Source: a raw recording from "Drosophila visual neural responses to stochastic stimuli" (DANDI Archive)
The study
The authors alter ion channel expression in single cell types of the fly motion-detection circuit and ask how input timing relates to the speed tuning of the direction-selective T4 (light edges) and T5 (dark edges) cells. Tm3 is one of the excitatory inputs to T4.

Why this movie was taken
It is one of many recordings, from manipulated and control flies, made to compare T4/T5 responses. This living female overexpresses the potassium channel slowpoke in Tm3. The optic lobe is imaged by two-photon microscopy (930 nm); GCaMP6f in T4 and T5 brightens as calcium rises. Left: fluorescence, fixed contrast. Right: dF/F against each pixel's 25th percentile in this clip, black -43.9%, white +495.0%. The clip covers 0 to 59.69 s, the first 780 of 12762 raw frames, 4 averaged per frame (about 0.31 s), so faster changes are blurred. Times assume 13 Hz; the series header says 3 Hz, taken to be an error. Scale and orientation are not recorded. Visual stimuli were used in the session, but what was shown here is not stored. Frames appear already motion-corrected, which can leave black margins and jumps; stripes or uniform flicker are probably stray stimulus light. No bleaching correction was added.

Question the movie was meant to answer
How does T4/T5 calcium behave during the visual session when Tm3 overexpresses slowpoke?

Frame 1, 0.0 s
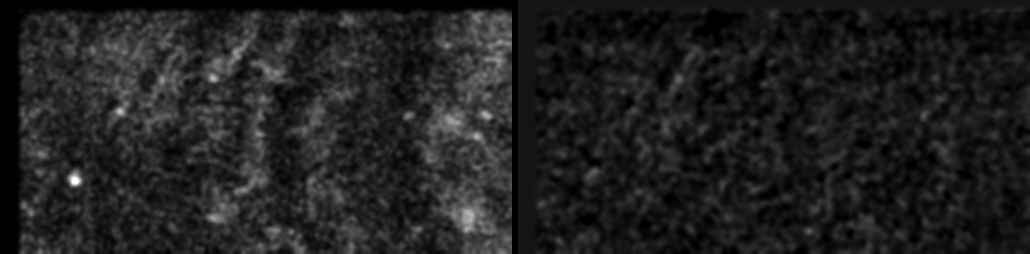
T4 and T5 cells compute the direction of moving edges. Each fly eye column feeds four subtypes of each, and their axons end in four lobula plate layers, one per preferred direction. T4 dendrites in the innermost medulla layer combine excitation from Mi1 and Tm3, which signal brightening, with differently timed inputs such as Mi9, Mi4, C3 and CT1; that timing helps set which direction and speed drive the cell. T5 does the equivalent for darkening in the lobula, using other Tm cells. Here Tm3 carries extra slowpoke, a potassium channel opened by depolarization and calcium, which would probably cut short or weaken its response and so alter T4's input timing. T5 lacks major direct Tm3 input, so it should be less affected, though GCaMP6f labels both types and one frame cannot separate them.

At present the population is near its low-calcium state. GCaMP6f outlines dim strands and patchy neuropil, with brighter tissue along one edge, but dF/F is close to baseline noise almost everywhere. A few curved, neurite-like segments stand slightly above it, perhaps from weak calcium or slight tissue displacement. The one intense spot barely rises in dF/F, so its brightness is mostly standing fluorescence, not a response.

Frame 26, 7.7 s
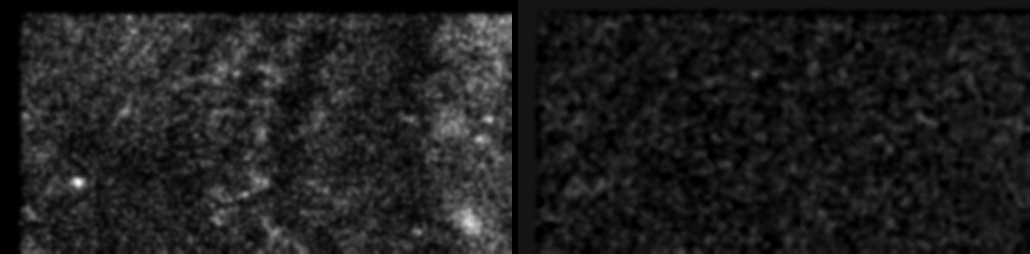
The T4 and T5 population settles to its low-calcium baseline and then stays there. At 0.3 to 0.6 s a few oblique strands and small swellings rise weakly in GCaMP6f dF/F, so the faint segments seen at the start were probably a brief, small response. After about 1.5 s nothing stands above brief flicker through 7.7 s. The strands look dimmer at the end partly because an even veil of background light, probably stray stimulus light, falls over the first three seconds; the strands' own contrast drops only slightly, which a small focal change could explain.

Such quiet is normal for these cells: in other work T4 and T5 respond weakly to static or uniform scenes, because they need correctly timed inputs from neighbouring columns to cross threshold. The background light is low and almost steady from about 3 s, which fits a dark, still display. The silence therefore cannot be credited to slowpoke in Tm3, since T5, which should be largely spared, shows no visible response either.

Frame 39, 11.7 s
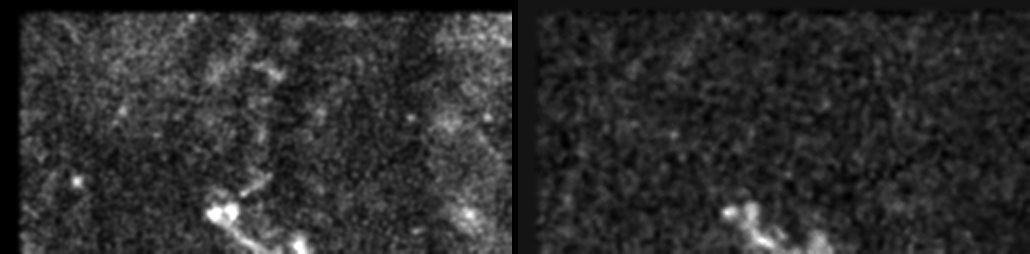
A small group of T4 or T5 processes has just become active while the rest of the population stays at baseline. GCaMP6f dF/F shows no local rise through 11.1 s; at 11.4 s a short oblique segment brightens at the tissue margin, and by 11.7 s a cluster of bouton-like swellings, joined by a thin process, has risen several-fold. The surrounding strands and bright spots keep their places and levels, so calcium entry explains this better than tissue sliding into focus, and stray light would not follow a neurite's shape. Even the strand next to the swellings does not rise, so it probably belongs to another cell or an inactive compartment.

Such a steep, local rise probably means synaptic input depolarized the cells enough to open voltage-gated calcium channels. The even background, probably stray display light, has been climbing since about 8.3 s, as if a bright edge were spreading over the screen. T4 cells answer brightening edges and T5 darkening ones (PMC5582866), so these are more likely T4. If so, extra slowpoke in Tm3 has not abolished their drive. Spontaneous activity is now less likely, but one event cannot exclude it.

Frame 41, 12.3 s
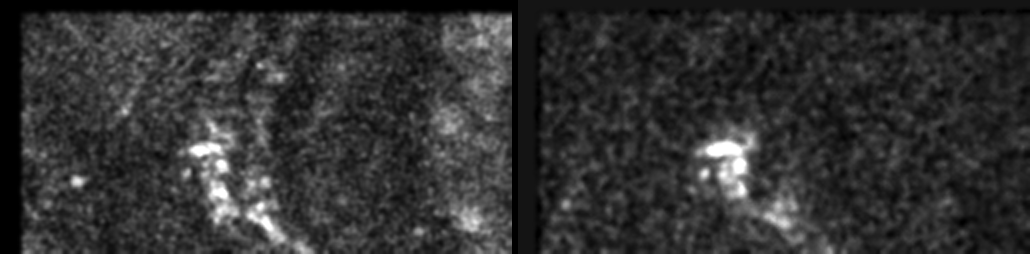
Calcium activity now travels through the T4/T5 tissue from one set of swellings to the next. The GCaMP6f swellings lit at 11.7 s brighten further at 12.0 s, while new ones beyond them switch on; by 12.3 s the strongest rise is in a short, curved segment farther along, and the first swellings and the process behind them are fading. A second, weaker band beside them shifts the same way. The standing bright spot stays put, so this is not tissue drift.

The optic lobe is retinotopic, so an edge crossing the visual field would excite neighbouring columns in turn, which probably explains this wave. Voltage would spread through one small neuron far faster, so successive cells are more likely to take part than one. The trailing decline fits calcium clearance after entry stops. The background light is still climbing, which continues to favour a bright edge and hence T4, the type that Tm3 feeds. The light and the calcium only coincide, however, so slowpoke's effect cannot be read from this.

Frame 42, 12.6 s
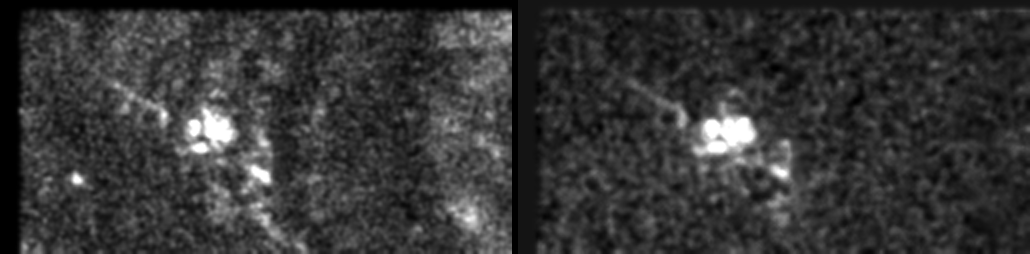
The calcium wave moves on to the next group of T4/T5 swellings. A compact cluster just beyond the earlier curved segment now exceeds the top of the dF/F scale, so its peak cannot be read, while most swellings behind it fall close to baseline. The weaker neighbouring band advances the same way. Each site is strongly active for only about half a second, as expected if a moving edge briefly crosses successive receptive fields; calcium entry probably stops promptly and clearance is quick.

A thin, hooked neurite on the far side of the cluster has also brightened modestly. It may be the axon or connecting fibre of a newly recruited cell, but no link to the cluster is visible in this plane. The two bands lie side by side and are probably adjacent lobula plate layers, each holding terminals of both T4 and T5 with one preferred direction (PMC5582866). The strong band would then hold cells that prefer this motion, and the weak one cells that do not, or out-of-focus terminals.

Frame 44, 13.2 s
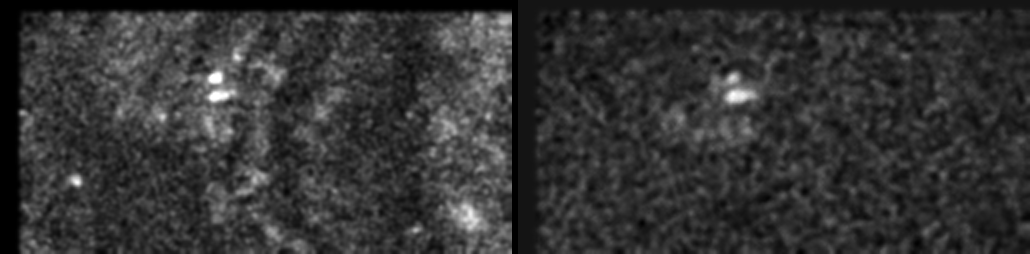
The calcium wave takes one more step and then dies down. At 12.9 s an elongated swelling beyond the cluster switches on while the cluster itself is already falling unevenly. By 13.2 s the cluster is only slightly above baseline and the elongated swelling has passed its peak. The weaker band beside it is silent too, so both finish within a few tenths of a second of each other, as expected if they are driven by the same passing stimulus. The background light stopped climbing at about 12.6 s, so a bright edge finishing its sweep, or leaving the visual region sampled here, probably explains the end, though activity may continue outside this imaging plane.

A small spot beyond the last swelling has brightened as well, with only a modest dF/F rise, so the wave has probably reached the next site weakly.

The hooked neurite stays active through 12.9 s and has faded by 13.2 s. That timing matches the cluster and suggests shared drive or a common cell, although a strand elsewhere also dims, so focus may contribute.

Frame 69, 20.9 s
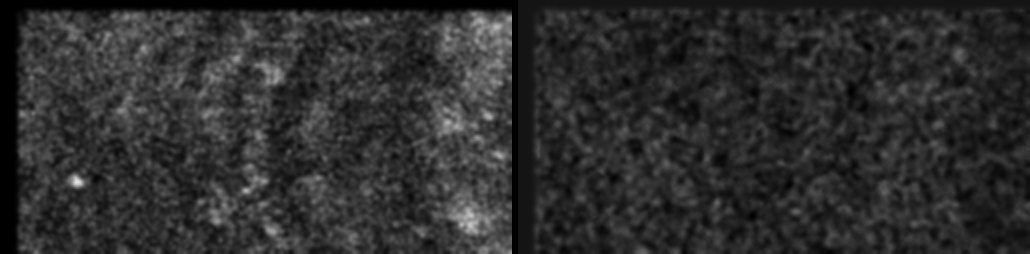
The T4/T5 cells have returned to rest after the wave and stay quiet. The last small swellings are weakly active at 13.5 s and reach GCaMP6f dF/F noise by about 14 s. From then through 20.9 s nothing lasts longer than a single grainy flicker. The dim strands and the standing bright spot remain in place, so lost focus does not explain the silence. Calcium entry has probably stopped, with pumps and buffers restoring the resting level in well under a second at most sites. The wave set off no lasting or rebound activity.

The background light stays high throughout, dipping only slightly near the end. If this is a bright, still display, the silence shows that these cells do not signal brightness itself; they need an effective moving edge each time, as known for T4 and T5.

One wave, without a matched control, cannot show whether slowpoke in Tm3 changed its duration.

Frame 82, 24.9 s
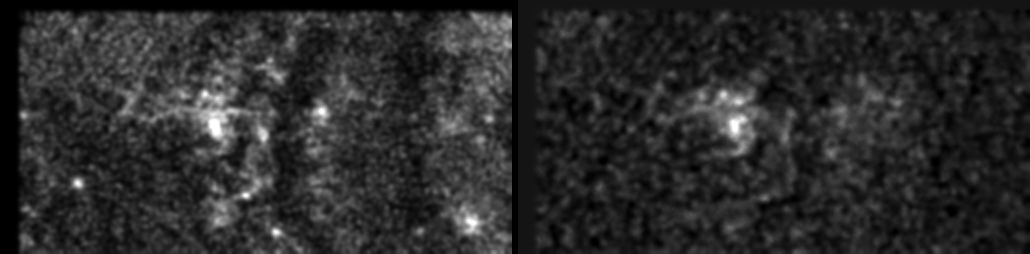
A second calcium wave crosses the T4/T5 tissue after about nine seconds of rest. The cells stay quiet through 22.5 s; at 22.8 s a short stretch of neurite rises in GCaMP6f dF/F, and at 23.1 s it is intensely active and beaded. By 23.4 s several parallel neurites beside it share the activity, and by 23.7 s the next one leads. At 24.0 s swellings in the same band that carried the first wave brighten several-fold; by 24.9 s these are near baseline and the next group, with a thin process running into it, is active. The wave therefore follows the same band in the same direction as before. A broad, diffuse band farther away, hardly active in the first wave, now joins in and advances in step.

Because each step lights a different fibre, successive cells are probably recruited column by column, with calcium rising in connecting neurites as well as terminals.

This time the background light is falling, from about 21 s, as if a dark edge were crossing. That would make these cells T5, whose terminals share layers with T4 (PMC5582866). The broad band may be T5 dendrites in the lobula, though its identity is not shown. As T5 lacks major Tm3 input, this wave is a poor test of slowpoke.

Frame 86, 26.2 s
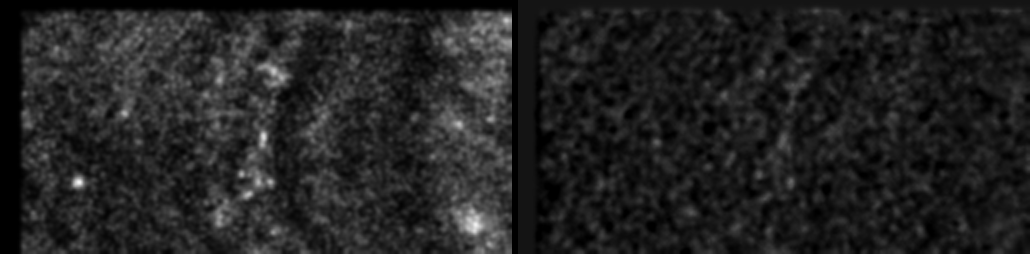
The second T4/T5 calcium wave takes its last visible step and ends. By 25.2 s the strongest swelling of the 24.9 s cluster has lost most of its GCaMP6f rise, while a branched mesh of fine processes and small swellings just beyond it lights up. The broad far band is strong at the same moment, resolving into its own branched pattern. Both fade together by 25.5 s and are almost at noise by 25.8 s. At 26.2 s only a faint rise is left, along the layer next to the one the wave used; it is too weak to call a new wave.

The mesh is probably the overlapping arbors of several cells, and its near-synchrony with the broad band again favours shared visual drive. This wave was visible for about three seconds, against two for the first, but the extra time is the early activity in the fibres: both waves cross the same stretch of swellings in about 1.2 s. The edges therefore probably moved at a similar speed. The background light is still falling as the wave ends, consistent with a dark edge, so T5 remains the likelier source.

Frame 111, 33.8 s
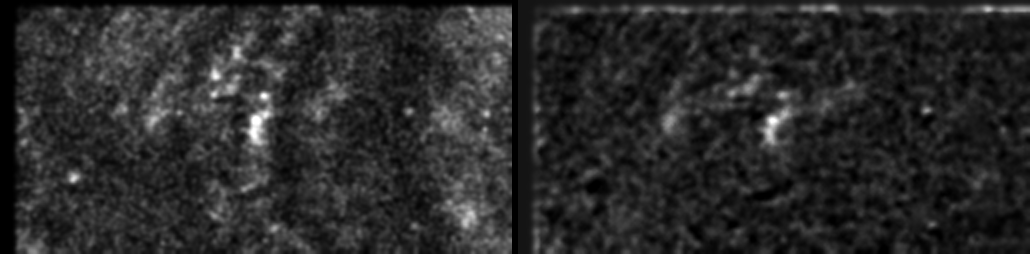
A third calcium wave enters the T4/T5 tissue after about six seconds of rest. From 27.4 to 31.7 s GCaMP6f dF/F stays at noise; at 32.0 s a faint rise begins in oblique neurites at the margin opposite the one where the first two waves began, and by 33.8 s an elongated swelling has brightened several-fold. A row of smaller swellings, the lower end of an oblique fibre and, very weakly, the broad far band are active with it. The tissue has shifted slightly, which explains the dark crescent below the swelling and the margin lines, but not so large a local rise.

The strongest site now lies in the layer that responded only weakly in the first wave. Different cells are therefore being driven, probably a subtype with another preferred direction, because adjacent lobula plate layers prefer opposite motion in pairs (PMC5582866).

The background light starts to climb again at about 32 s, together with the first fibres, so a bright edge and T4 are likelier here. The cells recover enough between waves to respond again, but this alone cannot reveal slowpoke's effect on Tm3 timing.

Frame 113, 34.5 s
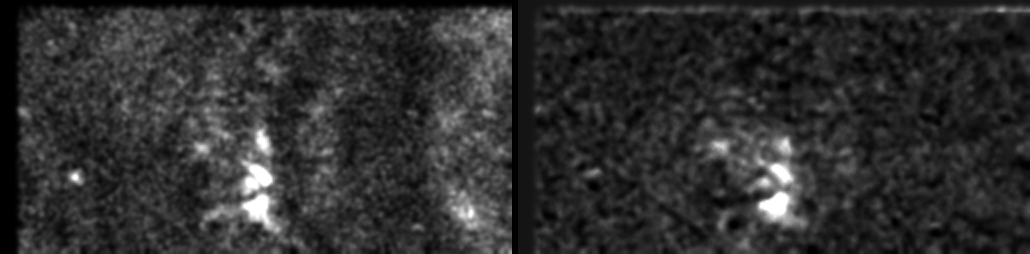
The third calcium wave strengthens as it recruits one group of T4/T5 swellings after another, travelling in the opposite direction to the first two waves and in the layer beside theirs. By 34.2 s GCaMP6f dF/F passes the top of its scale in a swelling overlapping the end of the elongated one, and in a compact swelling just beyond. At 34.5 s the rear site has fallen sharply, the compact one remains strong, and a large swelling beyond it switches on where only a thin neurite was visible. Paired dark and bright edges mark slight tissue displacement, but this cannot account for several-fold rises advancing in sequence.

Reversed travel together with a change of layer is what two neighbouring lobula plate layers with opposite preferred directions would give if the edge now moves the other way. Overlapping activity probably reflects successive columns whose inputs arrive before calcium has cleared from the previous group. The oblique fibre and earlier row fade, while a smaller swelling beside the main layer rises.

The broad far band shifts weakly, then nears noise while the main layer is strongest, much as in the first wave. Background light is still climbing at 34.5 s, so if a bright edge drives this wave, T4 cells respond strongly despite slowpoke in Tm3.

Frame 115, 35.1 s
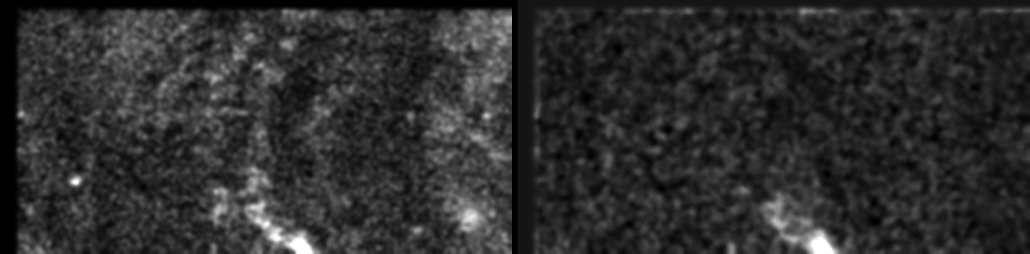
The third calcium wave is moving out of the imaged T4/T5 tissue. By 34.8 s the compact swelling has dropped close to baseline, while the large swelling beyond it stays above the dF/F scale and GCaMP6f rises along an oblique strand running from it to the tissue margin. By 35.1 s the large swelling keeps only a modest rise and the strand's far end has become the strongest site. The neighbouring band fades first and reaches noise by 35.1 s.

Although the strand looks continuous, its peak takes about 0.3 s to move along it. Voltage would cross one small neuron much faster, so the strand is probably a chain of overlapping terminals from successive columns, though one cell's compartments could differ in calcium timing. Activity still high at the margin means the wave has probably not ended but is continuing where this plane cannot follow it, so its full duration cannot be measured here.

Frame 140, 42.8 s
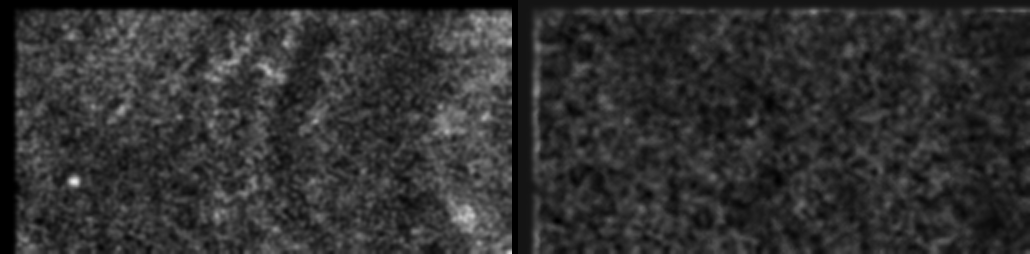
The T4/T5 cells settle back to rest after the third wave and stay there. The strand that was near the top of the GCaMP6f dF/F scale at the tissue margin at 35.1 s has lost more than a third of its rise by 35.4 s and is at noise by 36.0 s, with the swellings behind it equally quiet. Even the strongest response is therefore cleared in less than a second, probably because calcium entry stops once the edge has passed and pumps and buffers remove the rest. The dim strands and the standing bright spot remain, so lost focus does not explain the drop.

No rise longer than a single flicker appears through 42.8 s. Three waves have left no visible lasting calcium elevation or rebound.

The background light makes one more step up near 37 s and then stays high. The cells ignore both the step and the bright plateau, as they did after the first wave, which fits their need for motion across neighbouring columns. The rest between waves says nothing about slowpoke's effect in Tm3.

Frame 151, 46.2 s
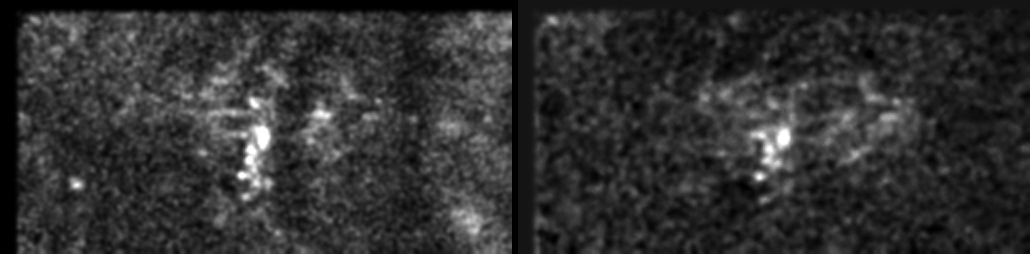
A fourth calcium wave has started in the T4/T5 tissue and is already moving. GCaMP6f dF/F is at noise through 45.5 s. At 45.8 s a narrow strip lights up across the tissue: one bright swelling and two smaller ones in the layer that carried the third wave, with weaker activity on either side, including the broad far band. By 46.2 s the first swelling has faded, a chain of closely packed swellings just beyond it has risen several-fold, and the far band has stepped forward with it. The standing bright spot shifts only slightly, too little to explain this.

Activity aligned across separate bands is what one edge would give if the bands map the same part of the scene. The wave uses the same layer and direction as the third, so the cells probably share its preferred direction. The strong chain is probably terminals driven near that direction, and the faint mesh may be connecting neurites or dendrites.

The background light has been falling since about 44 s, as during the second wave, which suggests a dark edge and T5. The broad band has been active mainly when light falls, strengthening the guess that it contains T5 dendrites. Slowpoke in Tm3 should matter little here.

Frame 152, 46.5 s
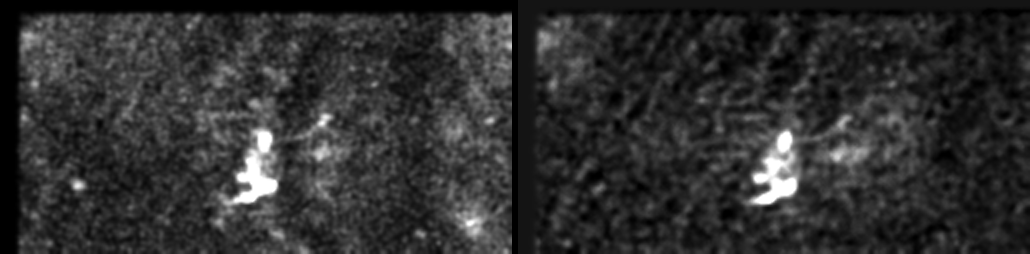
The fourth calcium wave strengthens as it advances along the T4/T5 chain. Within 0.3 s GCaMP6f dF/F passes the top of its scale along much of the chain, and the strongest growth is at the leading end, where a branched, elongated site switches on. The large swelling that led at 46.2 s stays strong although the front has passed it, so calcium entry there probably continues or has not yet been cleared. Saturation makes neighbouring swellings look fused, so cell boundaries and peak size cannot be read.

The mesh near the starting strip fades as the front leaves it. The broad far band does not retreat: its total response is unchanged, but it has moved forward and become concentrated in a brighter patch level with the chain. Both are therefore still following the same edge.

A thin neurite now runs from near the large swelling toward the far band and ends in a small bright enlargement. If the far band holds T5 dendrites, this could be a fibre linking a dendrite to its terminal, but its continuity with the swelling is not clear and a slight tissue displacement occurs in the same frame.

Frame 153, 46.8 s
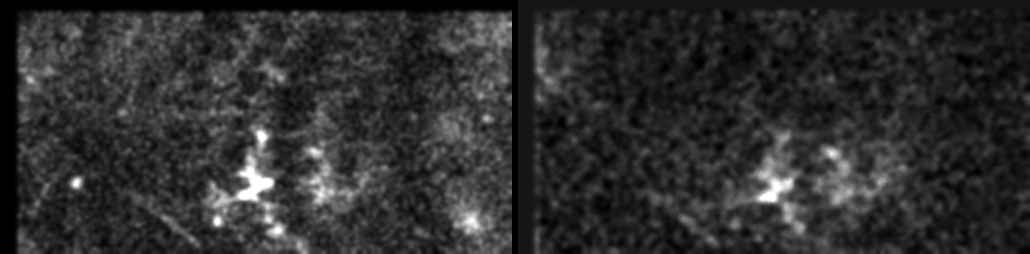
The fourth calcium wave passes its peak in most of the T4/T5 chain while activity spreads onward, and the broad far band reaches its own maximum. By 46.8 s the large swelling has fallen from above the GCaMP6f dF/F scale to a modest rise, so calcium entry there has probably stopped. The branched site at the leading end stays strong but smaller, and a few small swellings just beyond it switch on as the front moves along the layer.

The far band now brightens as a wide branched mesh, about half as much again as 0.3 s earlier, and stays roughly level with the front in the chain. It strengthens as the chain falls. The broad branching fits dendrites better than the compact swellings of terminals, so the difference may reflect how many T5 dendrites and terminals this plane cuts at each retinotopic position rather than two stimuli.

The thin neurite between the bands disappears and an oblique one appears on the other side, parallel to the fibres that led the second wave. It may belong to cells about to be recruited, though a small focal shift could contribute.

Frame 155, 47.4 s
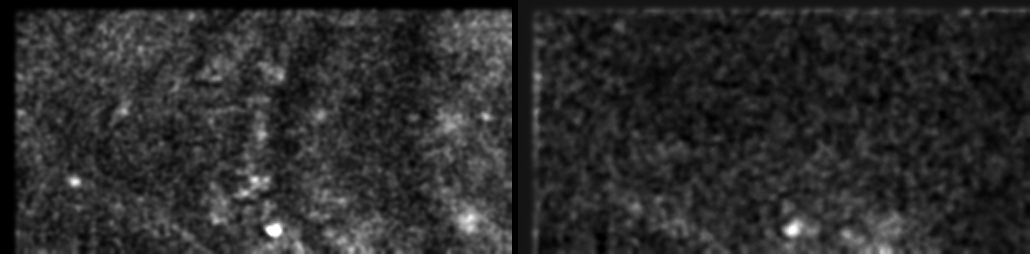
The fourth calcium wave moves out of the T4/T5 chain into the next cells and nears the edge of the imaged tissue. By 47.1 s the branched site has dropped steeply in GCaMP6f dF/F, while a compact swelling just beyond it, only modestly active before, exceeds the scale. By 47.4 s that swelling is smaller but still strong. The chain is then close to noise in dF/F, but its lower part remains brighter in fluorescence than during earlier rests, so its calcium has probably not fully cleared.

The far band loses its earlier mesh and becomes active farther along, near the same margin. Both bands therefore advance in the same direction at a similar pace, about 1.3 s for the stretch of chain, which favours one moving edge mapped twice. Light is still falling, consistent with a dark edge driving T5 terminals in one band and perhaps T5 dendrites in the other.

The oblique neurite strengthens at 47.1 s and largely fades by 47.4 s, so it probably carries a real calcium rise rather than a change of focus.

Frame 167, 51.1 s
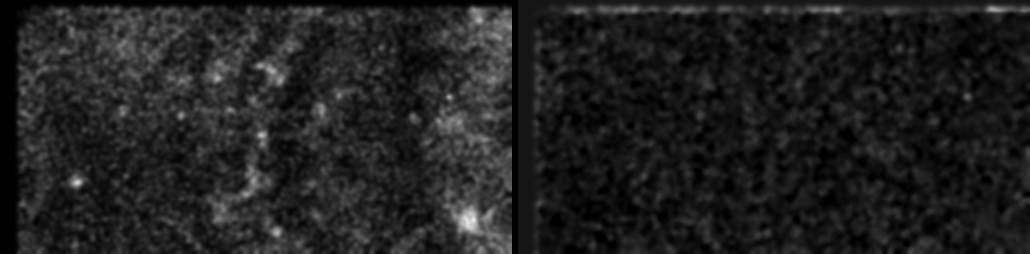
The fourth calcium wave leaves the T4/T5 tissue, and the chain it had crossed then shows a weak, slower second rise before the whole population rests. The compact swelling drops from strong at 47.4 s to a modest GCaMP6f rise at 48.0 s and nears noise over the next seconds, while the far band is at noise by 48.0 s.

The upper chain falls nearly to rest at 47.7 s, then its resting strands brighten again to more than twice their usual contrast by 48.3 s; the lower chain never fully clears. Both hold this level until 49.2 s and are fading, still above rest, at 51.1 s. Strands and patches elsewhere keep their usual brightness, so a focal shift is an unlikely cause. A fainter rise in this layer also followed the second wave, and none followed the first or third.

The common factor is falling background light, so these cells may be responding weakly to darkening elsewhere in their surroundings or to a poorly matched part of the dark edge; late calcium entry is also possible. Because bright-edge waves lack this tail, nothing links it to slowpoke in Tm3.

The oblique neurite flares once more at 48.0 s and is gone by 48.3 s.

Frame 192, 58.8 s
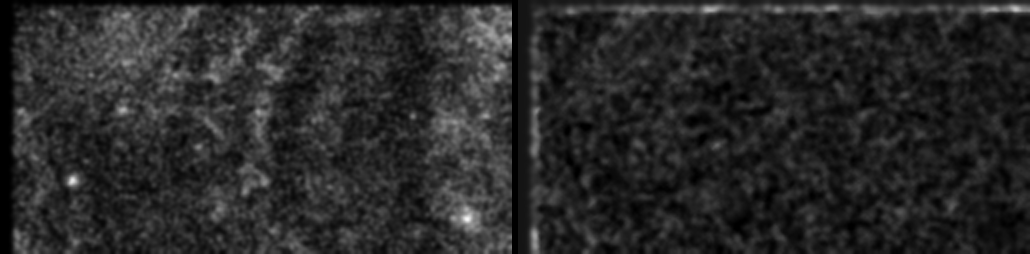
The T4/T5 cells stay at rest for nearly all of these eight seconds. The chain's weak second rise fades to its resting level by about 53 s, and GCaMP6f dF/F then remains at grain level in every band, although the resting strands stay visible. The weak rise set off no continuing activity. The background light reaches its lowest level over the same time and holds there, so a dark, still display again evokes nothing, as expected for cells that need moving edges.

From about 56.3 s the background begins to climb, as it did before the first and third waves. At 58.2 to 58.5 s oblique strands and a small patch near one margin rise barely above noise, and at 58.8 s the field looks slightly streakier. The tissue has shifted a little, with stronger margin lines, so these signs could be displacement or a very weak onset.

The light turns up or down about every 12 s, and each wave so far came within a few seconds of such a turn. Four waves show that the T4/T5 population can respond repeatedly in this fly, but without a matched control they cannot show how slowpoke in Tm3 changes it.

